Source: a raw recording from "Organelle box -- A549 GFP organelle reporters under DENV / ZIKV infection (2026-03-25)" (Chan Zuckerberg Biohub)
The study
Live A549 human lung adenocarcinoma cells, each well carrying one GFP-tagged organelle marker (NPM1, H2BC21, ACTB, SLC3A2 or G3BP1), were imaged in 3D every 6 h on a spinning-disk confocal in two uninfected wells, one Dengue-virus well and one Zika-virus well per marker.

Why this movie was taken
It is one field of an uninfected control well (A4), one of 17 uninfected SLC3A2 fields (wells A4 and B4), for comparison with 9 Dengue and 9 Zika fields. No virus was added here. Left panel: GFP-tagged SLC3A2, a plasma membrane marker, as a maximum projection that may not span the whole cell depth, shown with gamma 0.7 and fixed contrast; the brightest parts can saturate. Right panel: label-free phase reconstructed from brightfield, one plane, same field. There is no separate nuclear or infection marker. Scale 0.353 µm per pixel. Only 4 frames, at 0, 6, 12 and 18 h after the first, so cells can move, divide or detach unseen between frames. Bleaching, drift and focus are not corrected. Fields of one well may overlap and are not independent replicates. The field was not chosen for what it shows.

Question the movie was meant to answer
Without virus, how do cell number, shape, contacts and the SLC3A2 signal behave over 18 h, as a baseline for the infected wells?

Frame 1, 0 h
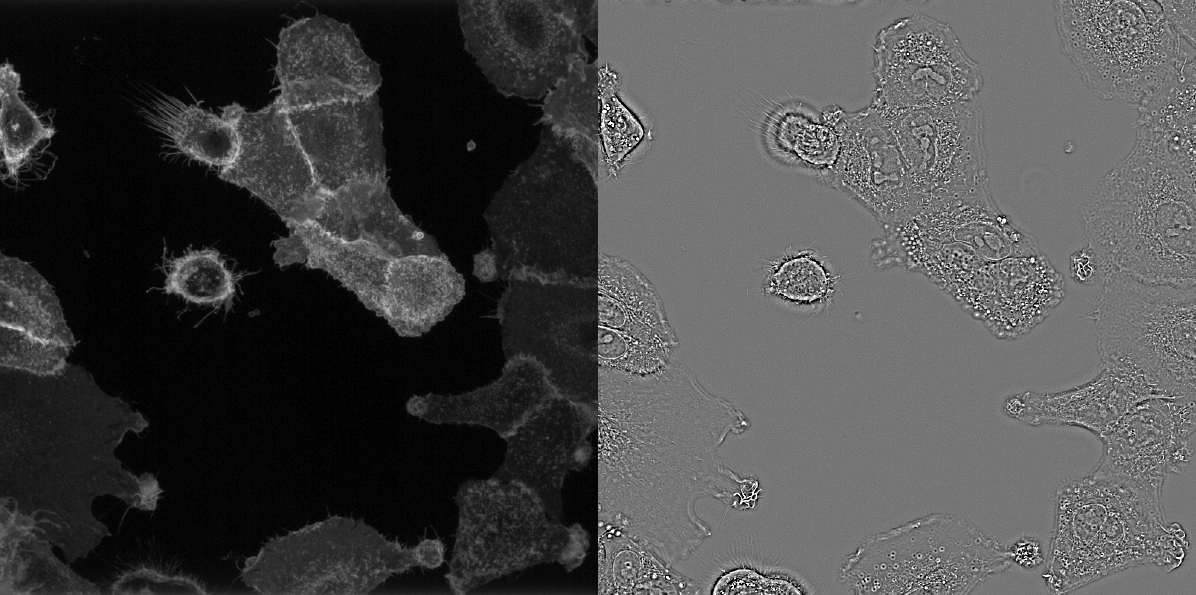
These A549 cells are lung carcinoma epithelial cells carrying GFP-tagged SLC3A2 (CD98 heavy chain). From other work, this glycoprotein escorts amino-acid transporters such as LAT1 to the plasma membrane and binds β-integrins, linking nutrient uptake to adhesion (PMC10562705). The marker therefore outlines each cell's surface, and this uninfected field asks how much shape, contact and signal change without virus.

The culture is subconfluent, with epithelial islands covering about half of the substrate. In the central island, spread cells hold neighbours along bright SLC3A2 seams, where two apposed membranes, and probably upright or overlapping membrane, add up in the projection. Short bright streaks and dots across their upper surfaces are probably microvilli and small ruffles. Phase shows nuclei with nucleoli in several spread cells, and the large cell beneath the left pair is thin and dim, as expected for widely spread membrane.

Four cells are compact instead. One, attached to the island, extends a fan of straight fibres away from it, either retraction fibres left as the edge withdrew or filopodia. A second stands alone, rounded and fringed with protrusions. Two more are cut by the field's margins: an angular one, and a two-lobed one with a fibre fringe that could be dividing or two apposed cells. The dark centres of the first two probably reflect limited projection depth. Mitotic rounding, weak attachment and early death all remain possible; fibres alone do not decide, because interphase cells that lose adhesion also leave them (PMC10165398).

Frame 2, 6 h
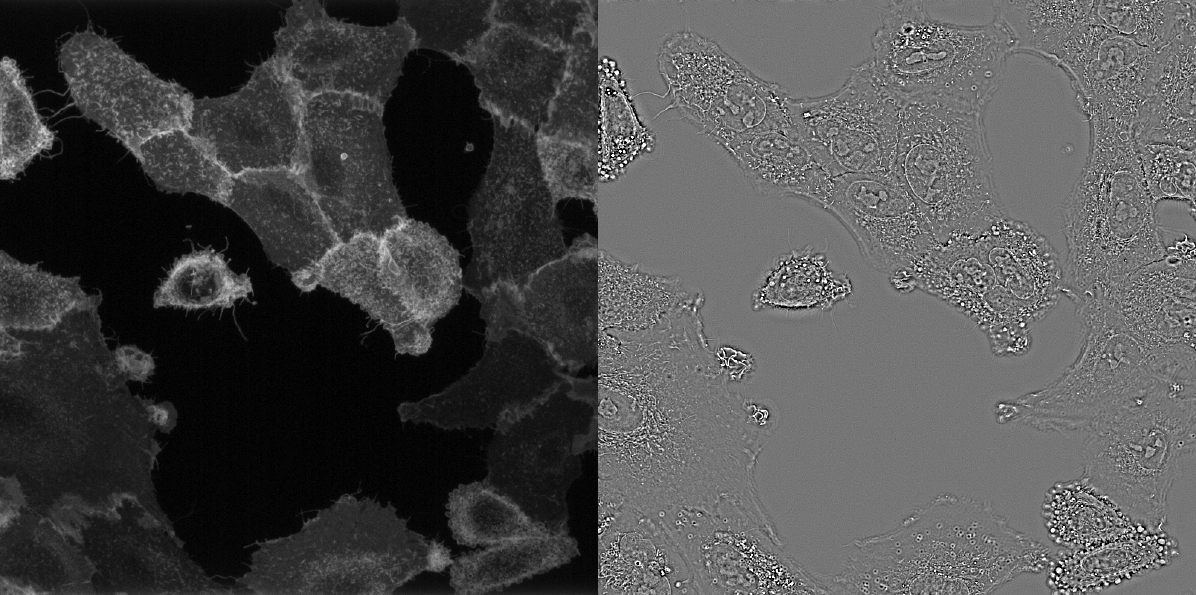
The uninfected culture is growing and closing its gaps, with cells now covering about 64% of the field, up from about half. Where one compact cell with its fan of fibres sat at the island's tip, two cells with matching surface texture now lie flattened against each other and share an SLC3A2 seam. The likeliest reading is that the compact cell was mitotic, its fibres were retraction fibres, and its daughters respread over that ground, all of which is now covered; in other cells, such fibres guide respreading into the mother's footprint (PMC7614879). The division itself fell between frames, so a neighbour moving in is not excluded. The two-lobed cell at the field's margin has also given way to spread cells. A spread cell at the lower right has given way to two compact, granular cells, each with a nuclear outline; because phase already showed two overlapping nuclear outlines there at 0 h, two overlapping cells drawing apart, or a binucleate cell dividing, fit as well as an ordinary division.

The isolated cell is still single, fringed and barely spread, now more angular. Mitosis averages about 45 min in human cell lines (PMC5077699), so persistent weak adhesion fits better than ordinary mitotic rounding.

The island's upper and lower ends now reach the right-hand sheet, enclosing a gap. SLC3A2 stays at the surface and seams. It is brighter in the two contracted cells than in the spread cell they replaced, probably because membrane is more folded or stacked in projection, but the spread textured pair at the island's lower tip is as bright as the compact isolated cell, so compactness is not the only cause.

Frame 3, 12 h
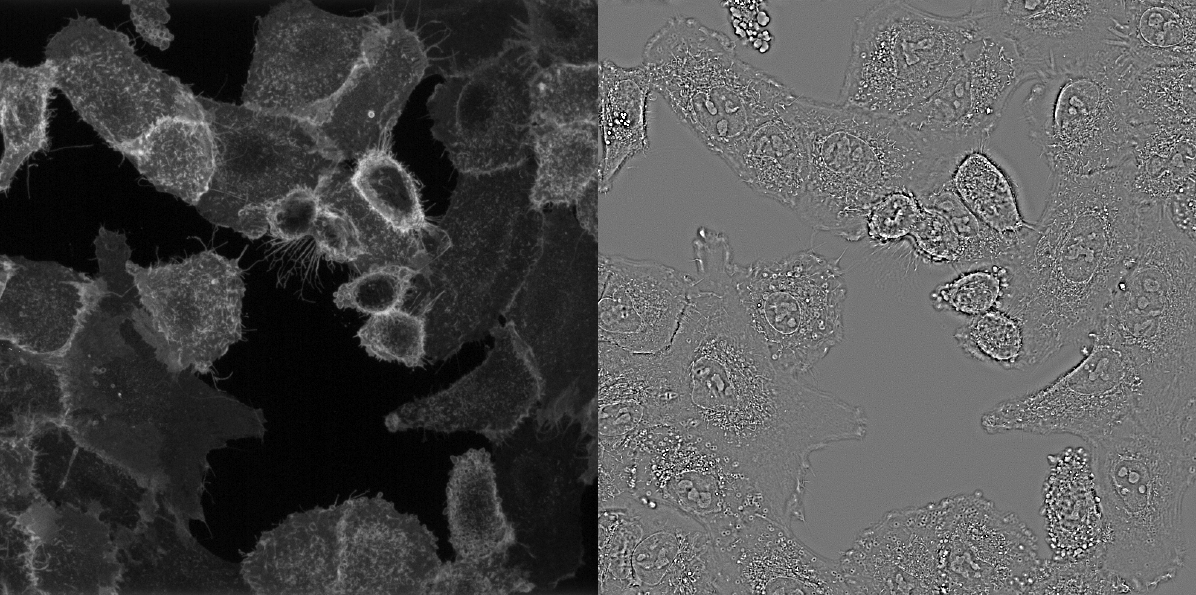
The uninfected epithelium is still closing its gaps, now covering about 78% of the field, but several cells at the island's lower end are compact. Two apposed pairs and an oval cell show strong SLC3A2 rims and dark centres, again probably from limited projection depth. The upper pair, joined at a narrow waist in phase, sits where a smooth, dimmer spread cell lay at 6 h. A fan of fibres runs from both its cells over ground that cells covered at 6 h, so these are probably retraction fibres. A spread mother that rounded up and divided would give this arrangement, making this pair the field's best candidate for recent daughters. The lower pair lies on ground held by the two textured cells at 6 h and could be those cells contracted or new daughters. The 6 h gap prevents tracing who came from whom.

A well-spread cell with a clear nucleus now covers the ground where the isolated compact cell stood, and meets the left sheet. It is most likely the same cell, flattened to roughly 1,000 µm² from about 700 µm², which would make it alive and slow to spread, its weak adhesion a passing state.

A granular, blebbed body carrying SLC3A2 has appeared on bare substrate at the field's upper margin; it may be a contracted or dying cell, or a fragment.

The large thin cell has pushed lamellae into open ground, probably by actin-driven protrusion, while its SLC3A2 stays dim. The right-hand sheet has advanced to the cluster, and the enclosed gap has shrunk to about a quarter of its 6 h area.

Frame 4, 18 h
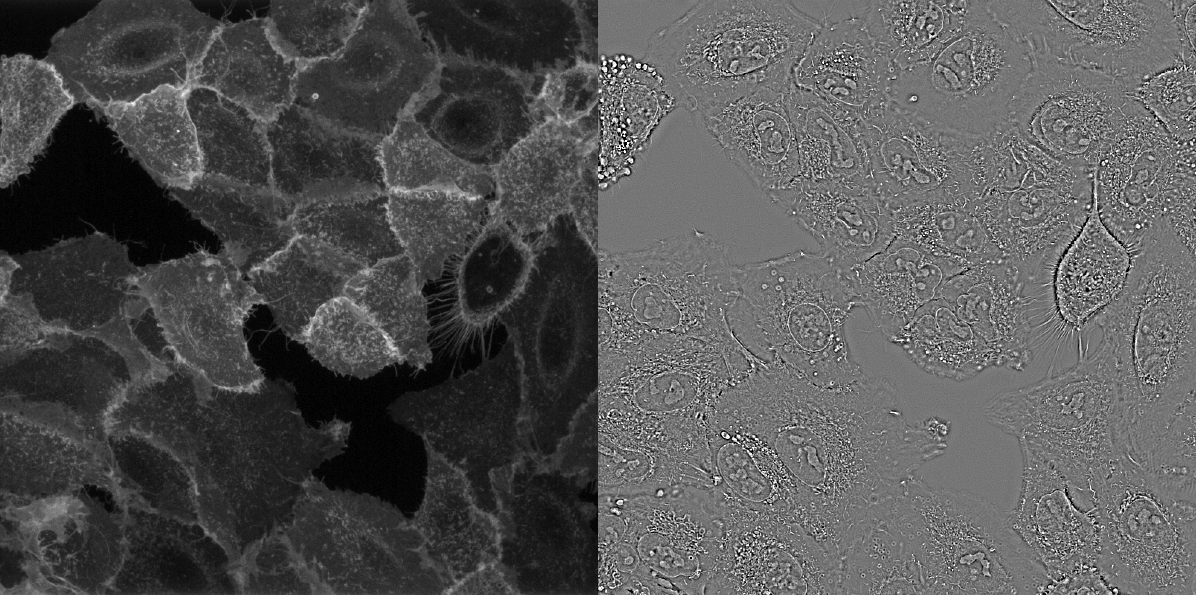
The uninfected epithelium is now nearly continuous, covering about 90% of the field. The compact cells at the island's lower end have given way to flattened, polygonal cells with clear nuclei, joined by bright SLC3A2 seams. One of them fills the ground that the fan of fibres marked at 12 h, as expected if cells respread along their own retraction fibres. The 12 h rounding was therefore probably reversible, and division followed by respreading fits the more crowded centre best, although migration between frames could also contribute and no individual lineage can be traced. The compact granular cell at the lower right has likewise given way to a spread one.

The island has merged with the right-hand sheet above, closing the enclosed gap, and meets the left sheet through the formerly isolated cell's ground. Spreading, migration and added cells probably all helped, leaving two main patches of bare substrate and a small one at the field's corner.

Beside the former cluster, one cell is newly compact and tapered, ringed by straight fibres over ground that was fully covered at 12 h, so a spread edge probably withdrew there. Phase shows no clear nucleus in it, but the isolated cell at 0 h lacked one too without evidently dividing, so mitotic entry is only one possibility beside retraction or detachment.

SLC3A2 remains at surfaces and contacts, still varying strongly between neighbours. As a baseline, uninfected cells appear to round up and recover, so rounding alone would not indicate infection.

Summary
A549 cells carry SLC3A2 at their surface, where, from other work, it supports amino-acid transport and integrin adhesion (PMC10562705). In this uninfected field, the cells turned scattered islands into a nearly continuous sheet, covering about 49, 64, 78 and 90% of the field in turn. At 0 h, spread cells shared SLC3A2-rich seams, while one compact cell trailed fibres at the island's edge, another stood alone, and two more were cut by the field's margins. By 6 h, two spread cells occupied the first one's place, probably daughters, and the island touched the right-hand sheet. At 12 h, several compact cells clustered at the island's lower end, one pair above a fan of fibres; the isolated cell had probably spread in place. By 18 h, flattened, joined cells with clear nuclei filled the cluster's area, including the fan's ground, although another fibre-fringed cell had compacted. Spreading, division and migration probably all closed the gaps. The likely cycle is retraction, rounding, division and respreading over ground marked by retraction fibres, but no division was caught, so lineage remains inferred.

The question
The movie answers this partly. Visible cells rise from a little over 20 at 0 h to about 37 at 18 h by eye, counting cells cut by the margins; division and immigration cannot be separated. Shapes range from thin and spread to compact, and several places holding compact cells in one frame hold spread cells in a later one: within 6 h for the tip cell and the 12 h cluster, within 12 h for the isolated cell. Contacts increase throughout, leaving two main gaps at 18 h. SLC3A2 stays at surfaces and seams with no field-wide loss; its mean display intensity over cells rises by about a fifth, but projection depth, cell crowding and uncorrected bleaching prevent claims about protein amount. Fusion or widespread death is not evident, though one blebbed body appears at 12 h. One field sets no range: coverage rose less in another field of this well (56 to 80%) and in one of the second control well (52 to 72%). This movie alone cannot show a virus effect; the full set of control and infected wells is needed.

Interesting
1. At 12 h, an apposed compact pair joined at a waist sits, with its fan of fibres, where a smooth spread cell lay at 6 h; a second pair sits where two textured cells lay. The first pair are the best candidate sisters; the second could be daughters or the same two cells contracted. Fibres do not settle it, because interphase cells losing adhesion leave them too (PMC10165398). Low to moderate confidence for the first, low for the second. Imaging every 5–10 min with a chromatin marker would test this.

2. SLC3A2 brightness differs several-fold between neighbours: the large thin cell stays dim from 0 to 12 h, while a spread textured pair at 6 h is as bright as the compact isolated cell. Membrane folding and cell height probably contribute; unequal expression of the tagged protein may too. High confidence in the difference, low in its cause. Full-depth integrated signal per cell, with a second membrane dye and surface antibody staining, would separate them.

3. Small granular, SLC3A2-bearing bodies sit at cell margins and tips in several frames, including beside the large thin cell at 0 and 6 h. They may be collapsed protrusions, shed membrane or apoptotic fragments from neighbours. High confidence they are present, low in their origin. Fast imaging with annexin V and a caspase reporter would distinguish these.

